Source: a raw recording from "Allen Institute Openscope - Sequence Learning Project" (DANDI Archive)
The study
Head-fixed mice on a running wheel passively watch three 2 s greyscale movie clips (A, B, C) while two-photon microscopy images visual cortical areas. Random-order sessions come before and after training on fixed A-B-C, to ask whether neurons come to predict a learned sequence and whether this is common to several areas.

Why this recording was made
It is one of many, not chosen for what it shows and possibly uneventful. It is a random-order session, 5 min in, with three earlier training sessions on record. Awake male mouse 703100, 143 days, Cux2-CreERT2;Camk2a-tTA;Ai93(TITL-GCaMP6f); posteromedial visual cortex (PM), 264 µm deep. GCaMP6f in upper-layer excitatory neurons brightens when a cell fires. Left: fluorescence. Right: same field as dF/F against each pixel's median in this clip, 0% black to +93% white; flickering speckle is noise. 161 frames, about 0.37 s apart (4 raw frames averaged), 0 to 59.58 s; 1.17 µm per pixel; motion-corrected, smoothed. Clips or grey screen change about every 2 s; grey starts at 0.8, 8.9, 24.9, 44.9 and 58.9 s. The mouse runs throughout (3 s means 15-26 cm/s). Single plane; brief events are blurred by averaging, and steady activity is hidden in dF/F.

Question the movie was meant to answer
Which cells, if any, change in fluorescence, when, and is there any relation to clips, grey screen or running?

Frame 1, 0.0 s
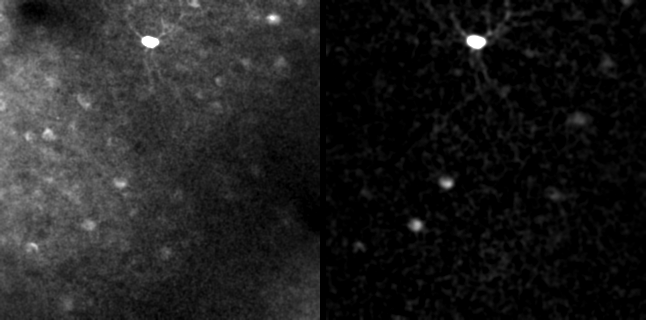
This is a slice of posteromedial visual cortex, where upper-layer excitatory neurons combine input from primary visual cortex and other areas with signals about movement and arousal. Each spike opens voltage-gated calcium channels; GCaMP6f binds the incoming calcium and brightens, then fades over several hundred milliseconds as calcium is cleared, so the signal follows bursts better than single spikes. The experiment asks whether experience of A-B-C has left these cells anticipating clips, here probed in random order while the mouse runs.

At the start, with a clip still showing, activity is sparse. One neuron is strongly active: its soma saturates and its dendrites stand above their own median, so calcium is raised in the branches too, probably through back-propagating spikes. Two other somata are moderately active, and a few are faintly raised. Most visible cells, including a bright one near the field's edge, are close to their median, which could mean silence or steady firing. The diffuse glow is mainly neuropil, unresolved axons and dendrites, and the dark patch near one corner is probably a vessel's shadow. These responses may have begun before the recording, so nothing yet ties them to the clip or to running.

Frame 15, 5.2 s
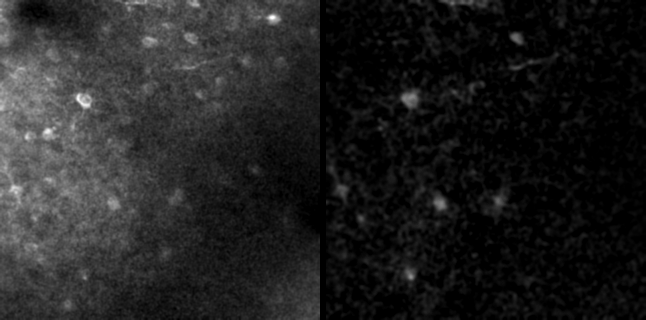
The active set turns over almost completely within five seconds, as expected if different PM neurons respond to different inputs. The dominant neuron still saturates at 0.7 s while its dendrites have already faded, probably because thin branches clear calcium faster than the large soma. By 1.9 s, about a second after grey began, its soma has fallen to roughly a third of full scale, and it rises only weakly at 3.4 s. This fits the end of a clip response, but a burst ending by chance would look the same.

Grey does not silence the slice. Within 0.3 to 0.7 s of its onset, a soma at the lower left and another in the lower half jump from near their medians to strong signals; both are bright at 1.5 s and then fade. An offset or grey response is plausible. At 2.6 s a previously moderate neuron saturates, and its neighbour below follows by 3.0 s, so their bursts straddle the start of clip B at 2.8 s and could be anticipation, early onset drive or spontaneous firing.

By 4.8 s almost every cell is near its median. At 5.2 s, about 0.4 s after clip C begins, another group is moderately raised, including a ring-shaped soma (GCaMP is excluded from the nucleus) and a thin neurite whose parent cell is unclear. Continuous running alone does not readily explain which cells switch.

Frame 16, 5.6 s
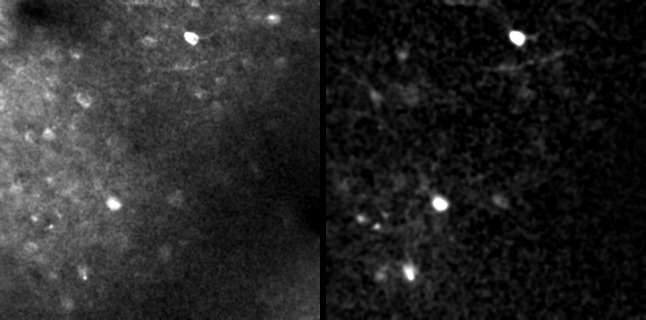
Several neurons are now recruited together, while another weakens. Two somata that were moderately raised at 5.2 s, one near the top and one in the lower half, now saturate, and the lower soma beneath them is close to doing so. GCaMP6f usually peaks within about 0.1 s of a brief spike burst, so a further rise this large suggests that they kept firing, although a burst starting late in the previous averaged frame could look similar. The top neuron also shows a short process leaving its soma, consistent with calcium entering a dendrite.

The ring-shaped soma has meanwhile lost about half of its rise but stays above its median, so its firing probably slowed or paused. Small bright spots appear among the lower cells; they could be dendrites crossing the plane or the edges of somata.

This is roughly 0.7 s after the change near 4.8 s. Shared visual drive is therefore plausible, with different cells responding at different delays, but one such coincidence cannot separate it from spontaneous co-activity or a running-related change.

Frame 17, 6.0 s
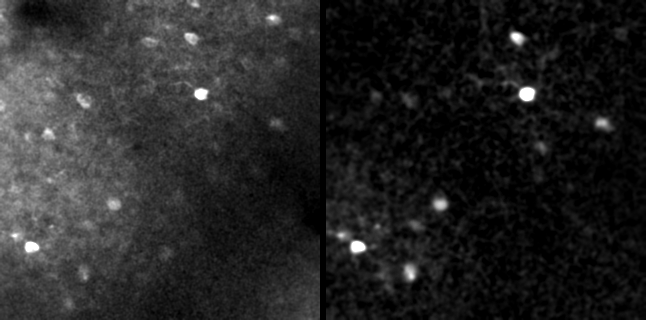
Activity passes to a different set of neurons in the middle of the presumed clip. A soma below the top neuron and another near the lower left edge jump from near their medians to saturation within one averaged frame, so each probably fired a burst of several spikes. A short process leaving the first also brightens, consistent with spikes invading a dendrite. A third soma, farther out on the opposite side, rises moderately.

The two neurons that saturated at 5.6 s have fallen to intermediate levels and the lower soma dims less, as expected if firing slows or stops and calcium is cleared. The top neuron's process and the long thin neurite are already nearly gone, again suggesting faster clearance in thin branches.

At about 1.2 s after the expected change, this handover is too late to be a simple onset response. The neurons may prefer successive features within the clip, but sequential spontaneous bursts remain possible without a repeat. Continuous running alone does not explain the switch.

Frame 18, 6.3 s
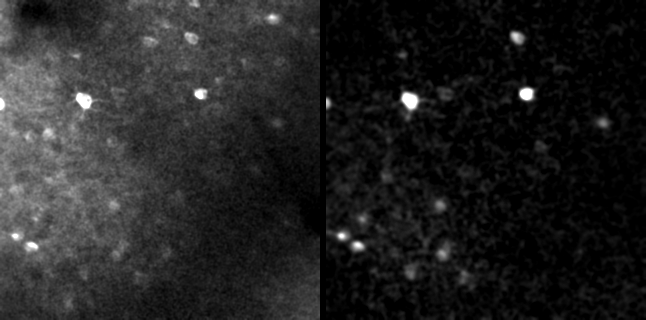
Recruitment continues late in the presumed clip, with another neuron taking over as the strongest. The ring-shaped soma in the upper left, which first rose at 5.2 s and was still modestly raised at 6.0 s, saturates within one averaged frame, and short stubs beside it brighten too, consistent with a burst of spikes raising calcium in its proximal dendrites. A soma cut off by the field's left edge also rises sharply, and the small bright body beside the lower-left neuron strengthens while that neuron dims. Their opposite changes suggest they are separate sources rather than one cell.

The neuron below the top cell still saturates, so any decline may be hidden. The top, mid-field and lower somata keep fading, consistent with calcium clearance after reduced firing.

This is about 1.5 s after the change near 4.8 s and before the next one near 6.8 s. Staggered bursts could follow successive movie features; anticipation or spontaneous firing remains possible, and a repeat would be needed to tell.

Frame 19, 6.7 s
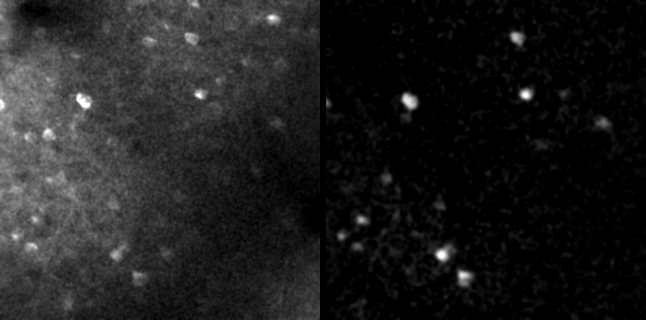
Activity passes to the lower part of the field as the previous burst ends. One lower soma climbs from a moderate signal to near saturation, its neighbour below rises from weakly raised to strongly active, and a small soma near the lower-left pair strengthens, so each probably fired a fresh burst. The first of these lies apart from the lower somata that fired at 5.6 s, so this is recruitment of another neuron rather than the same cells firing again.

The lower-left pair and the edge soma drop sharply, consistent with short bursts followed by calcium clearance. The upper-left neuron dips below saturation and its stubs fade, so its firing has probably slowed. The top neuron changes little, suggesting some continued firing.

This averaged frame may straddle the change near 6.8 s, so it cannot separate late-clip drive, anticipation, an early onset response or spontaneous firing.

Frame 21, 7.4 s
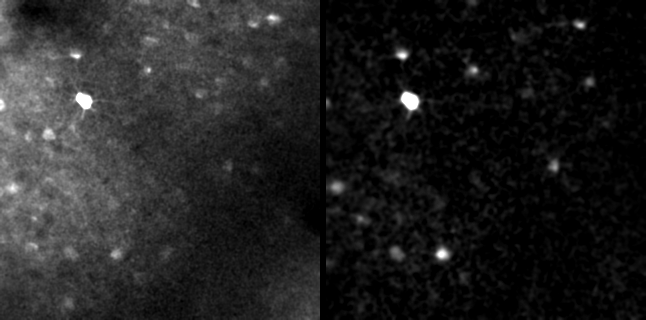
The population turns over again just after clip C ends and immediately starts again near 6.9 s. The previous group falls first: the top and mid-field neurons and the lowest soma dim sharply by 7.1 s and are almost gone by 7.4 s, as expected when firing stops and calcium is cleared. Most new activity follows at 7.4 s. Fresh bursts probably raise the soma above the upper-left neuron, one near the top right and weaker cells elsewhere; a small upper soma had already risen at 7.1 s.

The upper-left neuron, which held its signal through the change, now fires much harder. Its soma brightens strongly in raw fluorescence and several dendrites radiate from it, consistent with spikes invading its branches. The lower soma dips and then rebounds, so it probably fired a second burst.

Because the same clip is repeating, this turnover cannot be one clip's drive giving way to another's. Of about a dozen strongly active neurons in the first showing, only the upper-left neuron and the lower soma are strong now. The upper-left neuron may prefer C, while for most others the clip alone does not fix when they fire; adaptation to the repeat or spontaneous bursts could explain the difference. Running continues throughout.

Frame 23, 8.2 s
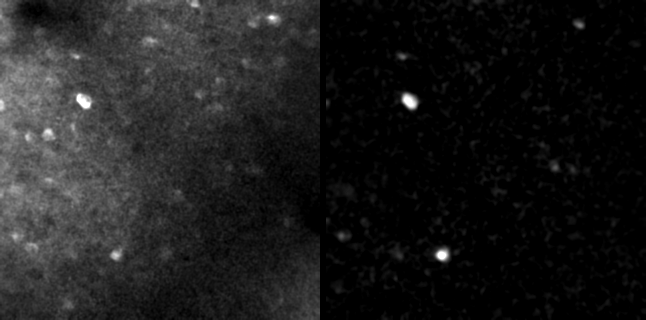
The burst that followed the return of clip C is dying away with little recruitment to replace it, leaving two strongly active neurons. The upper-left neuron probably fires much less now. Its dendrites have mostly faded by 7.8 s, while its soma shrinks and dims in raw fluorescence but is still near saturation at 8.2 s, as expected if a large calcium load is clearing, perhaps with some continued spiking. The soma above it fades stepwise, whereas the top-right one holds through 7.8 s before dropping, so their bursts probably ended at different times.

The lower soma behaves differently: it remains bright for 0.8 s with little raw decline, longer than one brief burst would normally sustain, so it probably keeps firing. The diffuse neuropil signal also falls, suggesting less activity in local axons and dendrites.

Grey begins only at 8.9 s, so this lull is not caused by clip offset. Nor does it simply reflect weak drive from this part of the clip, because about 1.2 to 1.5 s into the previous showing of the same clip many neurons were bursting. Adaptation to the immediate repeat, or a spontaneous change in excitability, fits better; running continues, so it alone does not explain the drop.

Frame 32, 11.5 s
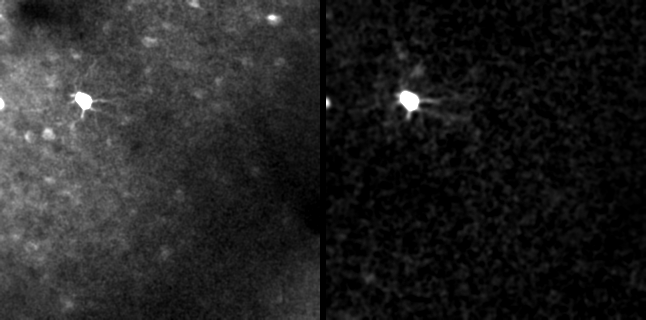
The slice goes quiet around grey onset, then one neuron fires far harder than its neighbours when clip C returns. By 8.9 s the upper-left and lower somata are already faint. They had been fading before grey, so its onset did not start the decline.

Activity during grey is scattered. A lower-left soma brightens moderately at 9.3 s, and an upper mid-field soma builds from 9.3 s to a strong peak at 10.1 s. The edge soma is strongly raised at 9.7 s, dips, and rises again by 10.4 s to stay bright at 11.5 s, which suggests repeated firing.

Between 10.8 and 11.2 s the upper-left neuron goes from faint to saturated and its radiating dendrites fill with calcium. The soma above it joins weakly. By 11.5 s the finer branches dim while the soma holds. The neuropil also rises slightly across the field, consistent with renewed input. The rise is not yet visible in the frame that begins just before C returns at 10.9 s, so it follows the onset, which favours a visual response over anticipation. This neuron was also active in both earlier showings of C, at 4.8 and 6.9 s, which makes a preference for that clip plausible, though three showings cannot exclude chance.

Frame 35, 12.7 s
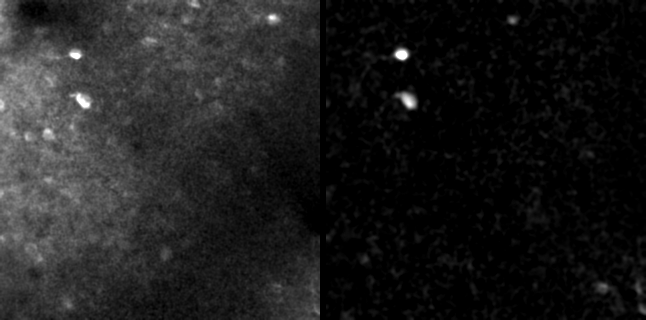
The upper-left neuron's burst winds down, and late in clip C the soma above it takes over. By 11.9 s the upper-left neuron's dendrites have almost emptied of calcium and the raised neuropil has fallen back. Its soma saturates until 12.3 s, then drops below saturation, as expected if a large load clears more slowly from the cell body; slower continued firing could add to this. A short process beside it stands out again at 12.7 s, perhaps local calcium or a slight depth shift. The edge soma also fades, so its long episode has probably ended.

The soma above had risen weakly with the upper-left neuron at 11.2 s and faded by 11.9 s. It goes from modestly raised at 12.3 s to saturated at 12.7 s, so it probably fired a second, much larger burst. After C began at 6.9 s it also fired at the onset and again, more weakly, late in the clip at 8.6 s. That similarity favours two features of the same clip driving it with variable strength, and argues against a fixed shared response with its neighbour. Anticipation of the change near 12.9 s or spontaneous firing remain possible. Elsewhere activity is weak and brief.

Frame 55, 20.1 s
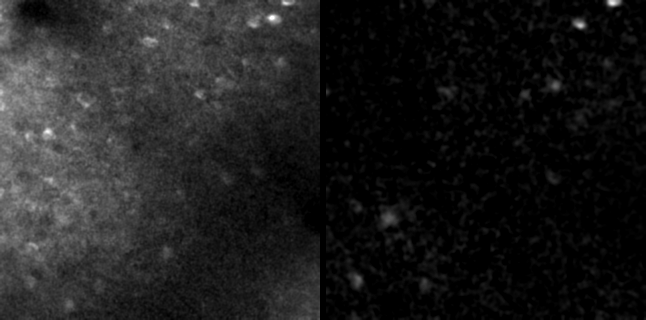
Activity moves through a succession of mostly different neurons, with none staying dominant. By 13.8 s the two upper-left neurons have lost most of their signal, as expected once firing stops, while a lower-right soma, which went from its median to strongly active at 13.4 s, saturates after a strong burst. Two mid-field somata are raised at 15.3 s, a scattered set at 16.4 s, a lower-left soma saturates at 17.5 s with weaker partners, and an upper-right soma brightens strongly at 19.0 s. By 20.1 s that one has faded and two others near the top-right corner are active.

The upper-left neuron stays at its median through both showings of clip A, from about 14 to 16.8 s, so it does not respond to every clip change. When C returns at 16.9 s it shows only a weak rise at 17.1 s, and when C starts again at 18.9 s it does not respond at all by 20.1 s. Preference for C therefore still fits, but with a response that varies greatly or fails from one showing to the next; in V1 too, repeated natural movies evoke sparse episodes whose strength varies between repeats (PMC8397750). The lower-left soma at 17.5 s was also active during C at 6.0 s. No grey falls here, and running continues.

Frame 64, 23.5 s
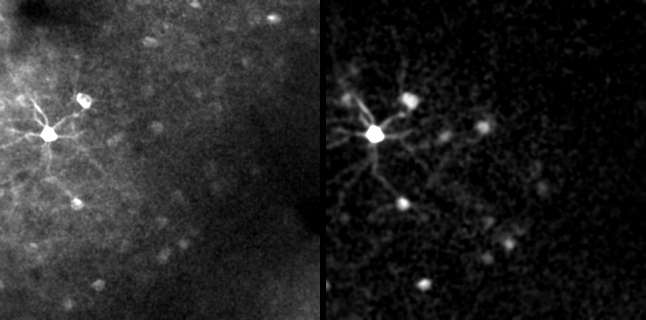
A neuron that has been quiet until now fires the strongest burst so far, just after clip C begins near 22.9 s. It lies below and to one side of the upper-left neuron followed earlier. Near its median at 22.3 s, it is moderately to strongly raised at 23.1 s, and by 23.5 s its soma saturates and calcium fills its radiating dendrites, probably as spikes invade the branches. The soma above it, which goes from near its median at 22.7 s to strongly active, is the upper-left neuron itself. Another soma below and several weaker cells join them. Some dendrites appear to meet neighbouring somata, but a single plane cannot show whether they connect. A soma near the bottom was already strongly raised at 23.1 s.

Before this, activity was sparse. The soma above the upper-left neuron fired late in the previous C at 20.5 s, as it had late in C at 12.7 s; one soma with short processes peaked at 21.6 s during A, and a ring-shaped soma at 22.3 s, each briefly.

The upper-left neuron has now risen within about 0.6 s of five of the six C onsets so far, weakly at 16.9 s and not at 18.9 s, and of neither A onset at 14.9 and 20.9 s. That strengthens the case for preferring C. The newly active neuron showed no comparable burst in earlier showings, so it gives no such evidence. Grey does not start until 24.9 s, and running alone does not explain the timing.

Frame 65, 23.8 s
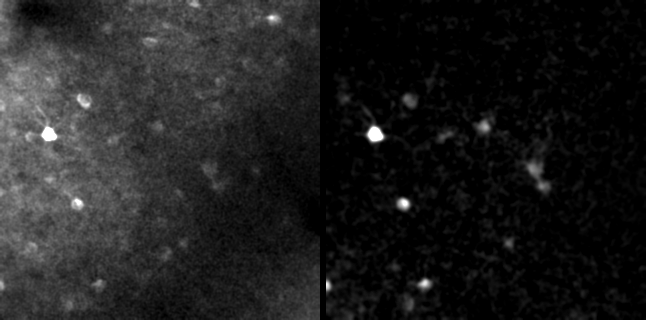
The burst in the newly active neuron is ending, about 0.9 s after clip C began and a full second before grey, so clip offset cannot explain it. Within one averaged frame its dendrites lose nearly all their calcium signal, leaving one short stub, while the soma stays saturated. Thin branches, with more membrane per volume, probably clear calcium faster; saturation hides any somatic decline or continued slower firing.

Its companions separate. The upper-left neuron above it falls from strongly active to weak, so its response here was shorter than in the C showings at 6.9 and 10.9 s, when it stayed near saturation for over a second. The soma below holds most of its signal, suggesting a later or longer burst. Their joint activity therefore reflects overlapping bursts rather than one uniform response. The neuropil signal also eases.

Recruitment moves elsewhere: two adjacent cells right of mid-field brighten moderately, and a soma at the lower left edge rises sharply. These later responses could follow other clip features or be spontaneous.

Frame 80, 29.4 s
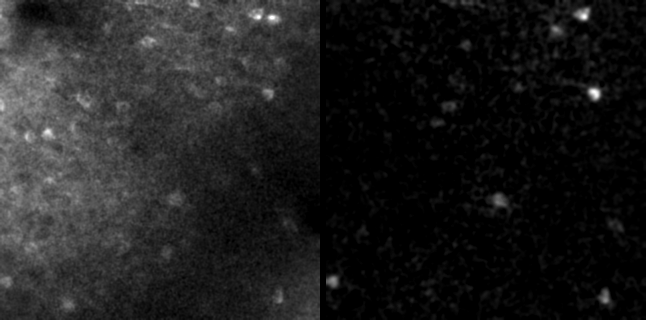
The slice quiets through grey and clip B, then a largely different group fires when A begins. The neuron that dominated at 23.5 s does not simply clear. Its soma falls below saturation by 24.6 s, then holds a moderate plateau from 24.9 to 26.1 s, well into grey, before dropping near its median by 26.8 s. Calcium clearance alone should give a steady decline, so it probably kept firing through the first second of grey. The soma below it fades before grey.

During grey, an upper mid-field soma rises and strengthens by 26.8 s. A lower-left soma and one at the top-left corner become strongly active at that same frame, which meets the onset of B near 26.9 s; anticipation, early onset drive and spontaneous firing all fit. The upper-left neuron followed earlier stays at its median in grey but rises weakly at 27.6 s, 0.7 s into B, so any preference for C is not exclusive. By 28.7 s almost every cell is near its median, although B is still playing.

At 29.4 s, about 0.5 s after A begins, somata at the upper right, mid-field and lower edges are active, probably from fresh bursts. The upper-left neuron stays quiet then. Clip drive is plausible for the new group, but one showing cannot establish it.

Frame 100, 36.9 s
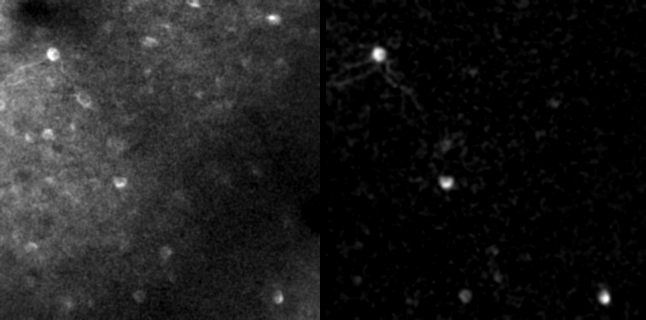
Different neurons fire in brief turns until a strong burst appears in the upper left. At 30.2 s the neuron that dominated the opening frames saturates again with calcium in its dendrites, and one at the left edge is strongly raised. Both have largely faded by 32.0 s. The right-hand soma, fading after 29.4 s, fires again and is near saturation at 30.9 to 31.3 s before it declines. From 33.1 to 33.9 s, early in clip B, hardly any cell is active, another lull without grey.

A lower-left soma then saturates at 34.3 s, two somata at the top edge follow by 35.0 s and two in the upper right by 35.7 s. At 36.1 s a compact upper mid-field body brightens with thin processes on both sides, together with two bottom somata.

By 36.9 s calcium fills the soma and dendrites of an upper-left neuron. It lies some 65 µm from the one that rose in C, which stays at its median, so this is a different cell. A mid-field soma is also strongly raised, while the lower-right soma stays bright. The frame may straddle the change from one showing of A to another, so late-clip drive, onset drive and spontaneous firing cannot be separated. No C is shown in this interval, and the C-responding neuron stays silent throughout, which fits its apparent preference.

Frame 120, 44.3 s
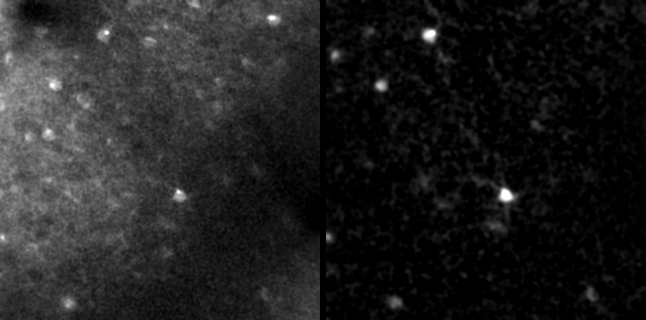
Small, mostly different groups of neurons keep taking turns, and the upper-left burst does not carry far into the next clip. That soma still shines at 37.2 s without its dendrites and is near its median by 38.0 s, so the cell probably stopped firing around the change. Two lower-left somata are strongly raised by then, and others replace them between 38.7 and 39.5 s.

A right-hand soma fires repeatedly. It jumps to a strong signal at 39.8 s, falls to moderate by 40.6 s, rises again to saturation around 41.3 to 41.7 s after A begins at 40.9 s, remains raised at 43.2 s and is nearly gone by 44.3 s. Its first burst came mid-way through B, so it is not purely driven by the onset of A. A mid-field soma that had fired at 38.7 s returns to its median and then jumps at 41.7 s, about 0.8 s into A, a fresh burst and not a gradual climb.

At 44.3 s, 0.6 s before grey, new bursts appear in a central soma with a faint process and in a top soma. A moderately active upper-left soma lies below the one at 36.9 s and is again distinct from the C-responding neuron, which stays near its median through these showings of A and B. Late clip features, anticipation and spontaneous firing remain possible for the new bursts.

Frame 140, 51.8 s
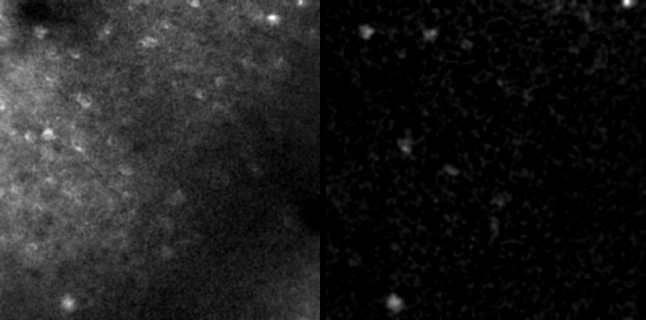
Grey onset brings in new neurons instead of silencing the slice, and activity then turns sparse. By 45.4 s, about 0.5 s into grey, the central and top somata have lost most of their signal, while a mid-field soma nearly saturates with a weaker small neighbour and a lower soma is strongly active. These probably fired bursts around clip offset. An offset or grey response is plausible, but late-clip drive or spontaneous firing also fits. At 46.5 s, still in grey, another small group including cells at the top right brightens. Much of this calcium has cleared by 46.9 s, when A returns.

The following clips recruit few cells, but one strongly. After a weak rise at 48.0 s, a top-left soma saturates from 49.5 s, about 0.6 s after B begins, and its dendrites fill with calcium at first, probably with back-propagating spikes. It stays strong to 50.3 s, is near its median by 51.4 s and rises again at 51.8 s, so it fired in separate episodes rather than steadily. A lower-left soma had saturated at 48.4 s, late in A. A bottom soma wanes and brightens again by 50.6 s. At 51.8 s the top soma re-engages weakly and a corner soma is strongly active.

The C-responding upper-left neuron stays at its median throughout. No C is shown here, so its silence is consistent with preferring that clip. Running continues throughout.

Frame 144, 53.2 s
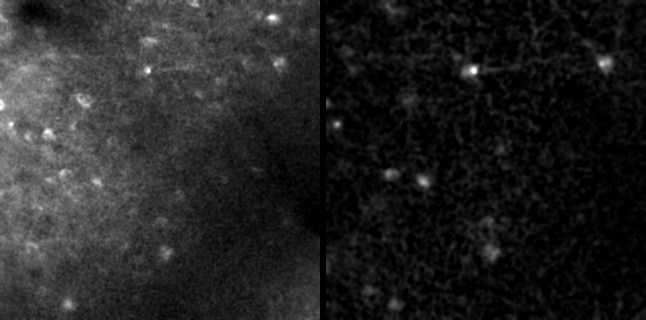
The active set passes through a local cluster and then to scattered cells around the change near 52.9 s. Two ring-shaped lower somata rise at 52.1 s. The lower one brightens further at 52.5 s, joined by a small neighbour and a raised patch of neuropil, suggesting that nearby cells and processes were active together before the change. A thin neurite to one side is also briefly raised. Meanwhile the top-left soma strengthens once more and then fades by 52.9 s, probably ending its long episode.

A mid-left soma jumps at 52.9 s. By 53.2 s a neighbour joins it, an upper-right soma becomes strongly active, and a compact upper mid-field body, already faint at 52.9 s, saturates with a long sideways process, probably a dendrite. Neuropil rises across the field, consistent with new visual input, although a slight depth shift could contribute. The mid-left and upper mid-field cells may have started too early for an onset response. The new clip is C, and the upper-left neuron that responded to it before rises only weakly by 53.2 s, with no calcium visible in its dendrites.

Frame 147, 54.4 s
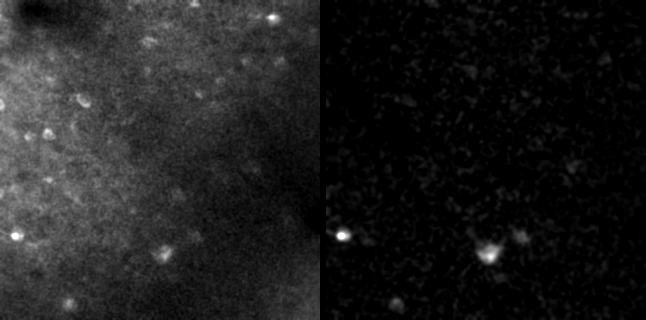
The activity around the clip change gives way to sustained firing in two lower neurons. The upper mid-field body loses its dendritic calcium by 53.6 s and its own signal by 54.0 s, while the mid-left pair also clears, as expected after short bursts. The upper-right soma fades a little later, and the raised neuropil falls back, suggesting a brief rise in local input.

The lower soma, already active before the change, dips to a modest level at 53.2 s and then climbs to strongly active by 54.0 s; at 54.4 s short dendritic stubs stand out. This stepwise climb suggests repeated spikes rather than one burst. A lower-left edge soma goes from near its median to strongly active by 54.0 s; its process then fades while the soma holds. Three upper cells rise moderately at 54.0 s and are nearly gone one frame later. One is the upper-left neuron that responded to earlier showings of C, now without radiating dendrites, so its response to this showing is weak, at most about a quarter of full scale.

The edge burst comes about 1 s after the change, favouring a later clip feature or spontaneous firing over an onset response.

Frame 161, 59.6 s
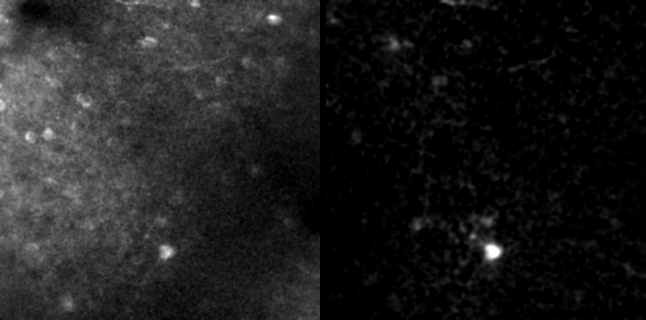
Brief bursts continue to pass between different neurons, then one lower soma fires strongly in grey. The two neurons active at 54.4 s decline by 55.1 s as a bottom-left soma strengthens; that soma stays raised through 57.0 s, suggesting further spikes. A right-edge soma is near saturation at 56.2 s, a lower-left soma has a moderate peak at 57.0 s and a mid-left soma a strong one at 57.7 s. They share no obvious delay from the changes near 54.9 and 56.9 s, both to clip B, and hardly any cell is active at 57.3 s.

Activity is weak at 58.8 s, but the lower soma, probably the one sustained earlier, is already moderately raised. At 59.2 s an upper mid-field soma and another lower one brighten soon after grey begins. By 59.6 s, about 0.7 s into grey, the lower soma saturates with patchy signal beside it, perhaps from its dendrites. Grey may have boosted its firing but probably did not start it. Thin neurites elsewhere could carry calcium signals or reflect a slight depth shift.

The upper-left neuron stays near its median through both showings of B. Over this minute it rose in six of seven showings of C, twice only weakly, and in only one showing of any other clip, also weakly. This is real evidence of clip preference in one cell. It says little about learned anticipation, which would need activity before an expected clip. Running alone does not explain which cells fire.

